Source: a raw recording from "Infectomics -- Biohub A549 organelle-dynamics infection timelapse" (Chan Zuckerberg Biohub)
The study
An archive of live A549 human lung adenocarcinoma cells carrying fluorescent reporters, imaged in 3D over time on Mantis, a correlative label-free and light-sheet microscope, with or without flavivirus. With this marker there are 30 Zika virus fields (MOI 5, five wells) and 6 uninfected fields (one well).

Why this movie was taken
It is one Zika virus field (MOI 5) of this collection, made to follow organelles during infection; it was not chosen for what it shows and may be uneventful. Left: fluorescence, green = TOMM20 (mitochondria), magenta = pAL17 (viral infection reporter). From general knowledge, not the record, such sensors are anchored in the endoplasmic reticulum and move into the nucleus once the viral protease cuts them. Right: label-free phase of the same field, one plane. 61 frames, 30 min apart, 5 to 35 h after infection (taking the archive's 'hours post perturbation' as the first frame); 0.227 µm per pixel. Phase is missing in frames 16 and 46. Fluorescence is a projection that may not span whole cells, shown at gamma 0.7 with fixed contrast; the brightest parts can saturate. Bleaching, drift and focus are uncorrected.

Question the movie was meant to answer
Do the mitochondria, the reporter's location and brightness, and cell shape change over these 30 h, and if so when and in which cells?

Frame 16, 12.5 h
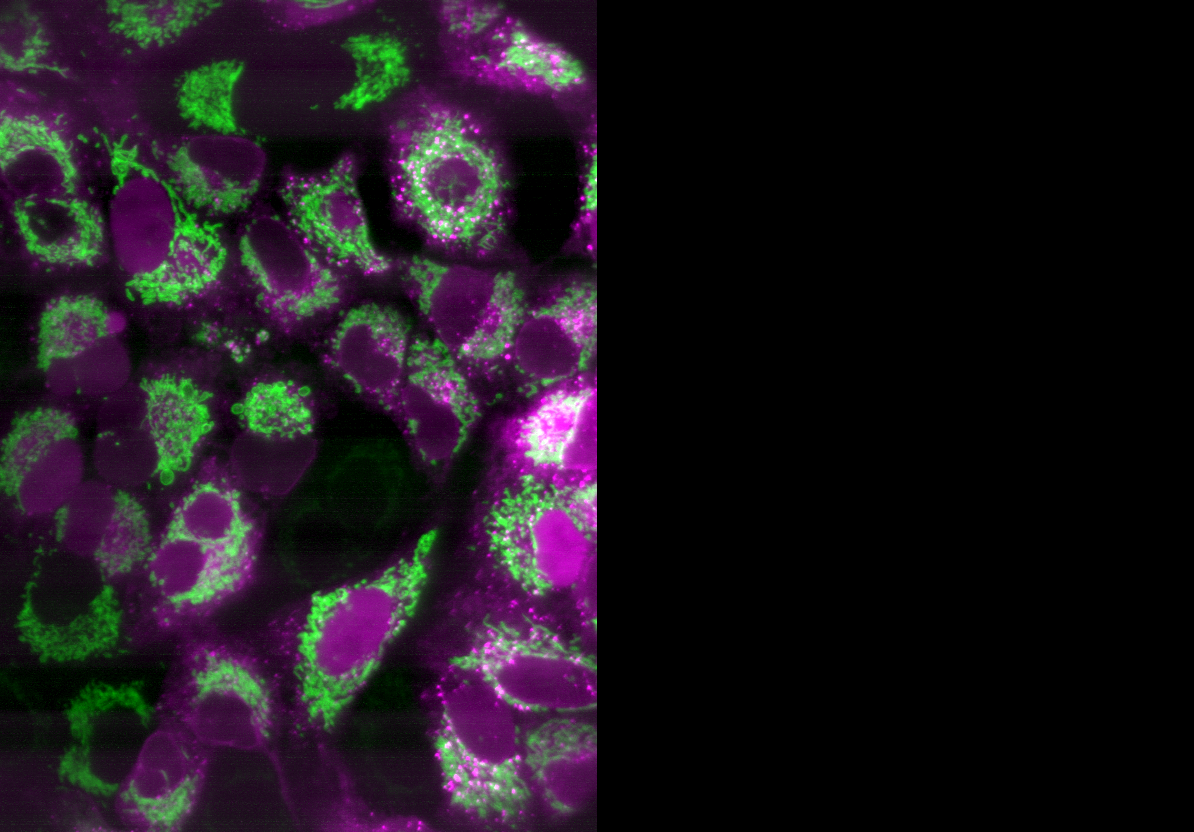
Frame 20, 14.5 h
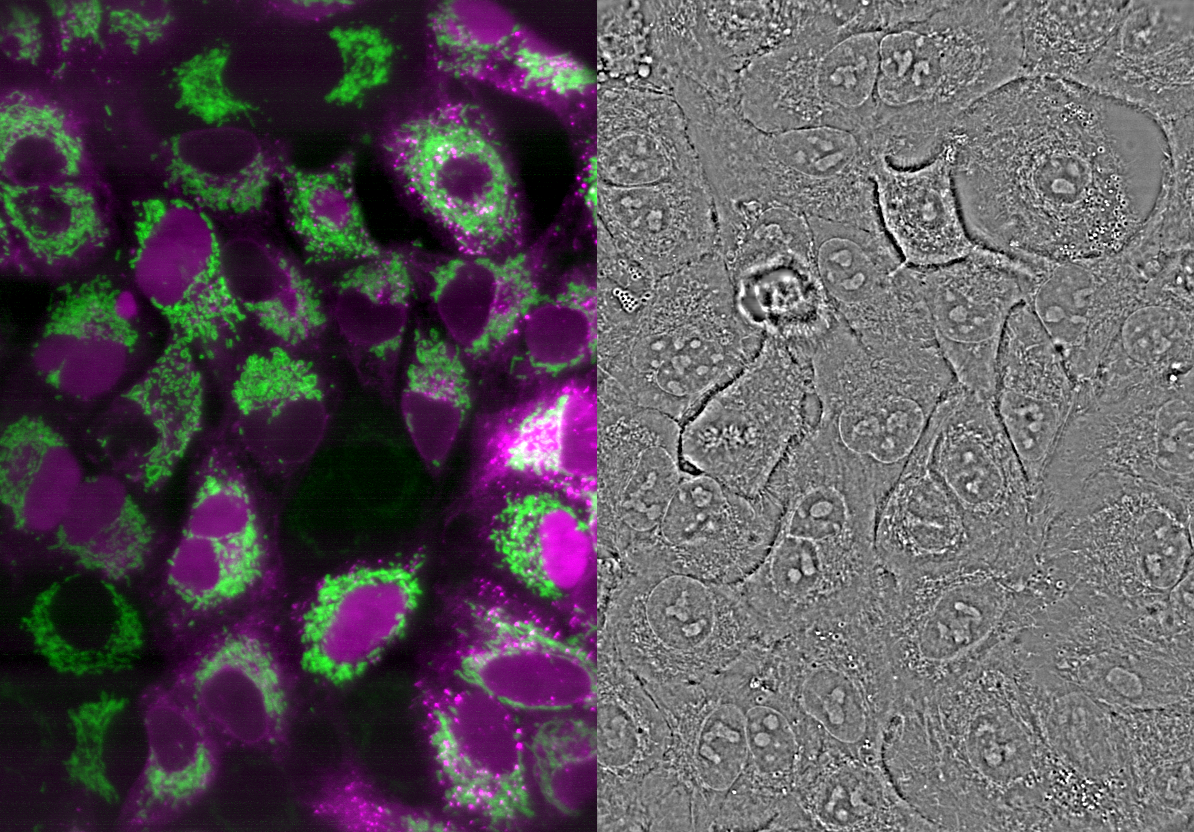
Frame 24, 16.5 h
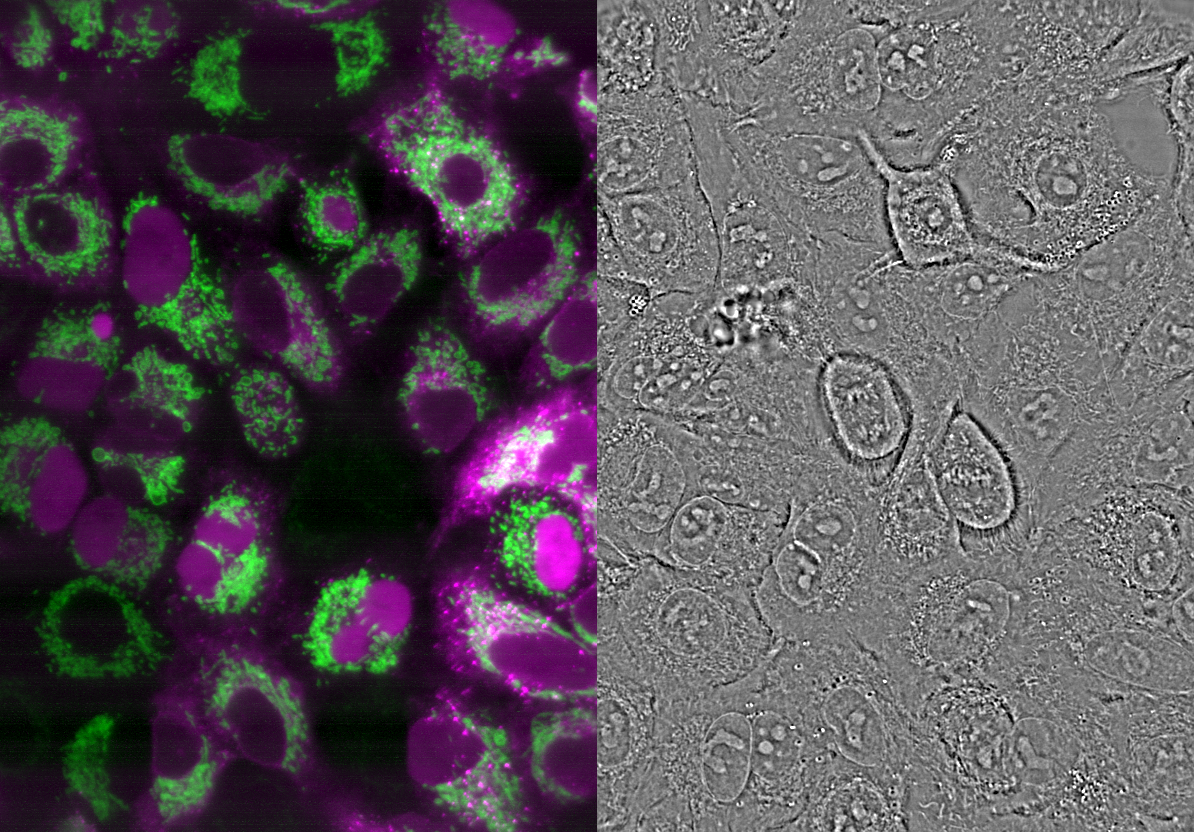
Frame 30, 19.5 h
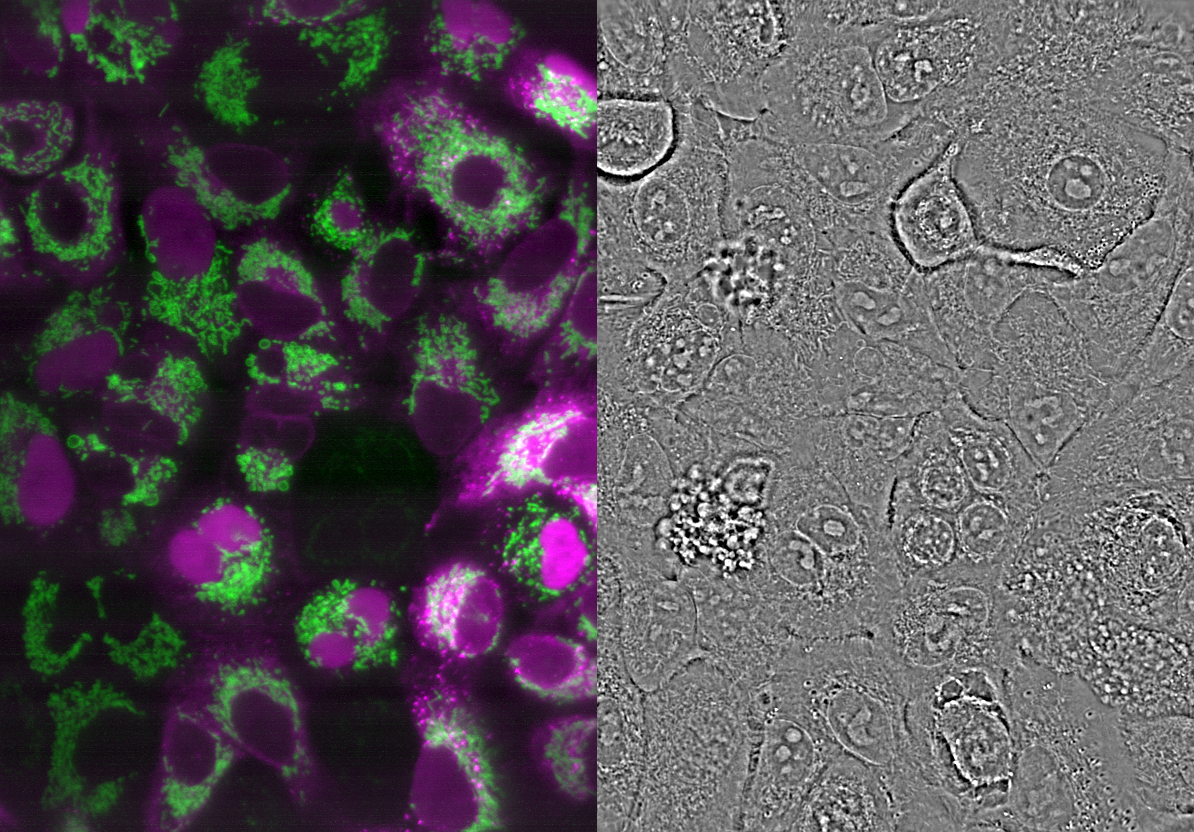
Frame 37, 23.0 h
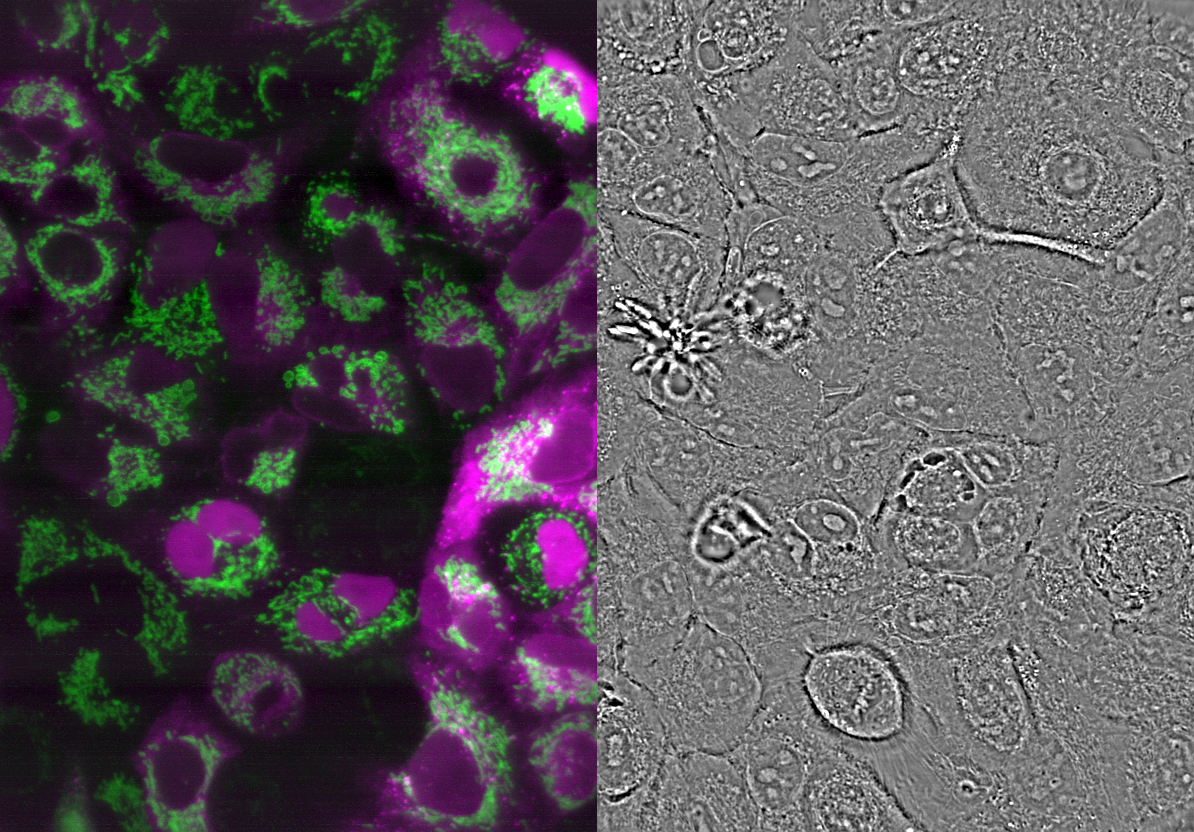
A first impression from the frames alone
A released nucleus loses its pAL17 while the cell stays alive. Frames: this nucleus is among the brightest at 13.5-16 h, then fades through 20-25 h until barely distinct by about 28-29 h, while its mitochondrial network persists. The edge and paired nuclei remain bright over the same hours, so uniform bleaching is insufficient. Inference: cleaved reporter is degraded, exported or no longer replaced, perhaps through virus-induced translation arrest or infection control; movement out of the slab is possible. If real, nuclear signal is not a permanent infection mark, and late counts underestimate infected cells.

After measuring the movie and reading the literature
Infection-marked nuclei fade while the cells live on
In Zika-infected lung cells the glow that marks a nucleus as infected fades over many hours, in one cell that clearly stays alive and to under half of its peak in 16 of 23 other nuclei followed; such weakening has already been described in print for a similar reporter.

What could not be tested comes first: there is no bleaching control in cells that have stopped making reporter, no measure of protein synthesis, and no full volume. The cause of the fading is therefore inferred.

A cell infected with Zika virus cuts a reporter loose from its endoplasmic reticulum, and the freed fluorescent piece collects in the nucleus. In the cell in question the nucleus fills until about 14.5 h while its cytoplasmic reporter drains away. It then dims smoothly, about sevenfold by 34.5 h, with a half-life near 6.4 h. Its area is roughly kept, its edge is sharp, and its mitochondria remain a focused network to the end, so it neither died nor visibly left the imaged slab. Late on it is bean-shaped beside a granular body, which looks like advancing infection, not recovery (inference).

This cell is not special. The nuclei named as staying bright fade too, only later. Across four Zika movies, 21 of 23 other nuclei followed for at least seven hours after their peak ended below 70% of it, and 16 below half. No released nuclei were seen in 2 of 2 uninfected fields, both from one well.

Part of this fading is what any cell shows. Between frames 24 and 48 three uninfected cells kept 70-75% of their reporter. The subject kept about 27%, and 8 of 15 other released nuclei kept clearly less than the uninfected cells; one was level and six lost no more, two of these still filling. A released nucleus without new supply should also bleach faster than an uninfected cell that replaces its reporter, so bleaching remains a large contributor. A projection could change brightness if a nucleus flattened, but roughly constant area and a tenfold fall in integrated signal argue against this for the subject.

The best account is that supply ends and the remainder turns over and bleaches. Repressed host protein synthesis, published for these viruses (PMC5225315), is a plausible reason, but untested here. Field TOMM20 falls in 4 of 4 Zika fields and less in 2 of 2 uninfected ones, yet also near two unreleased cells, so it does not settle the matter.

The record has no paper. With a similar reporter, in the same cell line and virus, others wrote that infected cells can be tracked 'even if the nuclear signal subsequently weakens because of decreased expression or stability' (PMC5850402). What is left is approximate rates and counts. The finding is real, common among the nuclei followed, and already known.

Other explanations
1. Photobleaching with no special change: about 20% as the main cause for the subject, and not excluded for the 6 of 15 nuclei that lost no more than uninfected cells. A rough fit to uninfected fields allows a bleaching half-life near 9-13 h if their whole early relaxation is bleaching against resynthesis (growth confounds it). Against it alone: subject 6.4 h versus edge D 12.9 h late in the same field, although D may still be receiving reporter, and local light dose was not measured.
2. Leaving the projected slab, or focus loss: about 4%. Edges and mitochondria stay sharp, area roughly kept, but depth cannot be measured.
3. Leak or export to cytoplasm: about 3%. No cytoplasmic rise seen.
4. Infection cleared: about 3%. No ER signal returns; bean-shaped nucleus beside a granular zone looks like advancing infection (inference).
5. Virus-triggered degradation of the reporter: about 10%, overlapping with the main account and not separable from ordinary turnover.
6. Display scaling, saturation or repeated frames: about 1%. Fixed contrast, linearised, no saturated pixels in the subject, no duplicated consecutive frames.

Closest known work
PMC5850402 (opened), the nearest: Zika NS4B-NS5 junction reporter with NLS-GFP in live A549 cells. It says infected cells can be followed after translocation 'even if the nuclear signal subsequently weakens because of decreased expression or stability (Movies S2 and S3)'. Same: cell line, virus, reporter principle, fading after release in living cells, proposed reasons. Different: mentioned in one sentence, in movies I could not view; no plot or rate of it in the passages read. Left as new: only approximate rates and counts, with uninfected cells for comparison.
PMC9640912 (opened at passages): dengue reporter, translocation from about 8 h that keeps increasing in the time course; no fading in the passages read.
PMC5225315 (opened at passages): dengue and Zika repress host translation (dengue in A549, Zika in Huh7); mechanism only, no reporter decay.
PMC8265652 (abstract only): Zika unfolded protein response in A549.
PMC10754076 and PMC13517270 (abstracts only): perinuclear replication compartments.

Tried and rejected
- The first automatic track of the subject jumped between cytoplasm and nucleus before frame 16, and later ones failed from frame 41 or 48; replaced by hand-placed centres with outlines shown.
- Tracks E2, F and late G in a check slipped onto other cells and were not used.
- Movement out of the slab, spreading and export were examined and not supported.
- The contrast 'this nucleus fades, the others stay bright' was rejected: the others fade too.
- Half-lives over fixed frames 28-48 were meaningless in nuclei still filling.
- TOMM20 near single cells as a read-out of shut-off: not discriminating.
- My earlier wording that fading in general exceeds bleaching was narrowed after the per-cell uninfected control: 8 of 15 only.

